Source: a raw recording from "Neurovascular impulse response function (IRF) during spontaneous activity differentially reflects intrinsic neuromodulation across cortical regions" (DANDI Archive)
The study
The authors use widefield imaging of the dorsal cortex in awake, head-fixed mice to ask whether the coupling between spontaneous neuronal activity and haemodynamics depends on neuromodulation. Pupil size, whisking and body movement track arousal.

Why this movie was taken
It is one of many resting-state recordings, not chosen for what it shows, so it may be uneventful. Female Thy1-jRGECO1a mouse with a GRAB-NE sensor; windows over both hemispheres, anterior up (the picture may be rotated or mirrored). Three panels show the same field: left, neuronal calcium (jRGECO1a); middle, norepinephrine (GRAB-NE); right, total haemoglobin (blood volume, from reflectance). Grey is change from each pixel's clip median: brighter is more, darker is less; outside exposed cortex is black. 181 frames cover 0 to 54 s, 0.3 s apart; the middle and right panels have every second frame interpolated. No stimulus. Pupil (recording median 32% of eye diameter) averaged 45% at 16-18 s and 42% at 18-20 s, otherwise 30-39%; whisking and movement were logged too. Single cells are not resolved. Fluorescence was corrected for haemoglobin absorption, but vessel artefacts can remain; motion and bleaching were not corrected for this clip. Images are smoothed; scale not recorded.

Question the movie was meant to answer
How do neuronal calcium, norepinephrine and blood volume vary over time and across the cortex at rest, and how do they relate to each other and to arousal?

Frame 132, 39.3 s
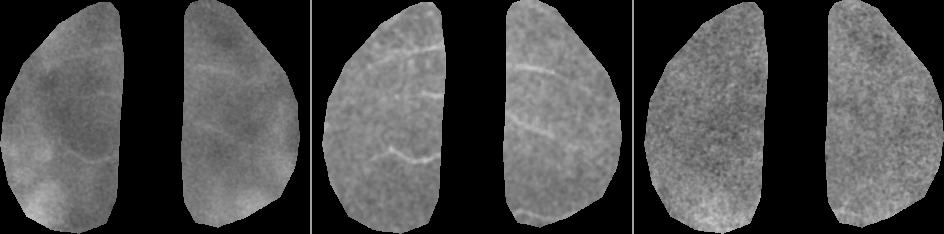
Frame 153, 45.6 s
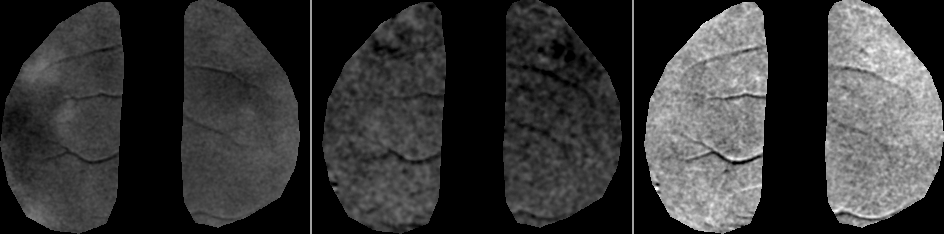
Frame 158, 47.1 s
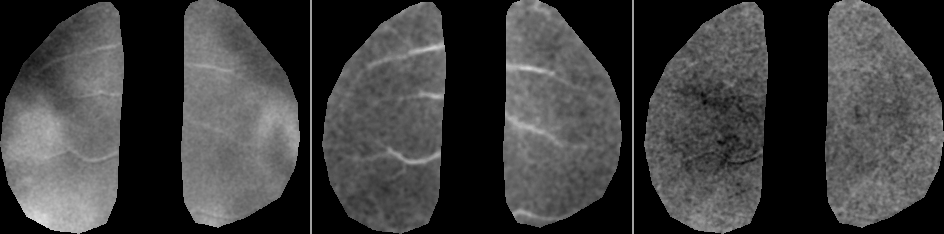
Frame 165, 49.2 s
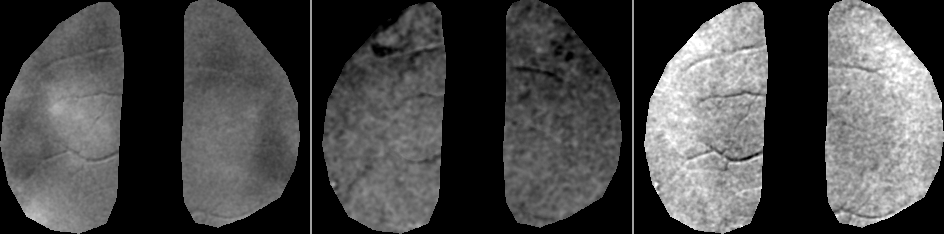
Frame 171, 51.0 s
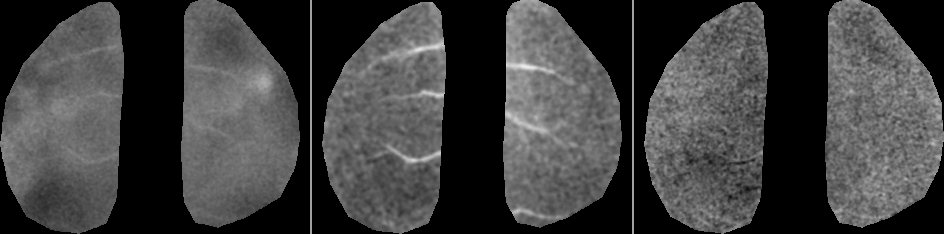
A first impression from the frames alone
A blood-volume drain may start at one small vessel segment before the rest of the cortex empties. Seen: at 43.2 s total haemoglobin is fairly high across the field except for one tiny, sharply dark, curled spot in central cortex. By 44.7 s, around the 44.4 s trough, the spot sits within a wider dark central zone with fine dark branches. The same place is again among the darkest at 47.1 and 47.7 s, and probably at 39.9 s. Inference: one arteriole segment or branch point may constrict first and repeatedly, with reduced tone in its neighbours following by conduction or shared drive. The notes treated these drains as uniform or systemic; a fixed early site would argue for a local component. Established: constriction and dilation can conduct along arteriolar walls. A fixed optical flaw exposed by slight brain shift is the main alternative.

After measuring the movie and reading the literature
One tiny cortical vessel dimmed slightly early
In one resting mouse a tiny curled vessel lost blood volume clearly before the cortex around it in 1 of 13 blood-volume falls, and at most by a hair in the others, so it looks like a reactive small vessel and has not been shown to start the falls.

The first reader saw a tiny curled dark mark in the blood-volume panel at 43.2 s and suggested that a drain begins at one vessel segment. The deciding tests, raw reflectance at each wavelength, the full 10 Hz recording and vessel diameter, could not be run here.

The mark is there. At frame 145 it is 1.22 uM below its ring while the ring is still at baseline; 361 same-shaped masks elsewhere had an SD of 0.14 uM and none was as low. The mask was drawn on that frame, which flatters the number; with a plain disc 3 of 435 other places had a larger residual at some time. The mark begins at 42.6 s and lasts to 44.4 s, and brain-shift scores are near zero at 43.2 s.

The same curl is significantly visible in 11 of 91 real frames, dark in 7 and bright in 4, and can be seen bright at 16.8-17.7 s. A fixed shape that both gains and loses blood suggests a vessel; that it is an arteriole is inferred. The norepinephrine and calcium panels carry no matching mark at 43.2 s. Against a clean reading, the spot follows local norepinephrine excess (r=0.43) and a vessel component (r about -0.4), so some artefact remains possible.

The lead is clear in 1 of 13 drains: 0.47 s before the ring, earlier than all 300 comparison sites. In the other 12 no drain is individually significant, yet 10 of 12 lags are negative. A slight general head start is therefore possible, as a quick, reactive vessel would give, but every lag is below the 0.6 s sampling step. In the 42-44.4 s drain a much larger posterior area also fell early, and no front spreads from the spot. Norepinephrine rose across the whole cortex, not locally, and local calcium was raised rather than lowered before the dip. Because 29% of frames after 30 s are followed by a global fall anyway, one dip before a drain is weak evidence that it started it.

The curl did not stand out in the same mouse's other run. Short dark marks are visible in 2 of 5 other movies, one with the mutant sensor; their identity and timing are untested.

Spontaneous tone change in single arteriolar segments is known (PMC12096159), vessels weight global swings differently from nearby pixels (PMC4922613), and directly evoked constriction stays local (PMC9481242). The record does not mention single-vessel onsets; the paper was not found. So: a local vascular component is supported, one early fall is seen, and a repeated starting site is not shown.

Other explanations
1. Recurrent starting site that recruits neighbours by conduction: about 6%. For: the 0.47 s lead in 1 of 13 drains and the negative sign in 11 of 13. Against: the other 12 are each within the null range; no outward front in the lag map; in the same 42-44.4 s drain a posterior area of 837 px also fell about 0.39 s early.
2. Shared drive with a chance or one-off early fall at this segment: about 15%. For: global norepinephrine rose from -0.58% at 42.0 s to +1.09% at 43.8 s, with no local excess at the site; a global fall above 0.8 uM follows within 1.2 s of 29% of frames after 30 s. Local calcium was raised, not lowered, at 42.3-43.2 s, so a local drop of activity is not the cause.
3. Optical flaw exposed by shift, or single-wavelength or correction artefact: about 8%. For: PC2 and norepinephrine correlations above. Against: PC1 (main motion) r=0.02, motion scores near zero at frame 145, no black-white doublet, no fluorescence imprint at 43.2 s. The expected imprint (0.5-1%) is my estimate.
4. Noise or selection: about 1%; three real samples in a row, and the shape returns.

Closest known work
Nearest opened: PMC12096159, spontaneous vasomotion in individual pial arteriolar segments of unanesthetized mice by two-photon microscopy. Same: spontaneous tone change at single segments. Differs: no test of timing against a cortex-wide drain. 
PMC4922613 (opened): awake mouse haemodynamics split into local and arousal-linked global parts; notes strong weight differences between vessels and nearby pixels. Differs: no single-segment onset. 
PMC9481242 (opened): constriction evoked optically in arteriolar muscle is highly localized and does not propagate. Same: segment-confined constriction. Differs: evoked. 
PMC7481125 and PMC7935492 (abstracts only): retrograde dilation, evoked. PMC11177117 (abstract only): imaging method. 
Left as new: one example of a segment falling 0.47 s before its surround in one drain, in widefield haemoglobin data; the early timing is unreplicated.

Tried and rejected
A focal-event detector that removed six principal components missed the spot itself, so its empty result was discarded (PC4 carries the spot). A second detector found the spot but also 24-160 events per movie, many of them edge or vessel-motion marks, so its counts are not used. Shape matching in the same mouse's other run found nothing above threshold. Lag maps for six drains show early regions that differ from drain to drain. Lagged correlations of the spot excess with calcium (at most 0.31), norepinephrine (0.17) and global haemoglobin (0.29) are weak. Not done: timing of the dark marks in the other two animals.
Could processing have made it? Subtracting one median per pixel cannot create a transient. Smoothing (0.8-1.5 px) can round the shape. Interpolated frames were excluded from all timing. The 0.6 s sampling limits every lag, and a 54 s excerpt chosen around no event gives only 13 drains. An error in the authors' haemoglobin conversion cannot be excluded without raw reflectance.

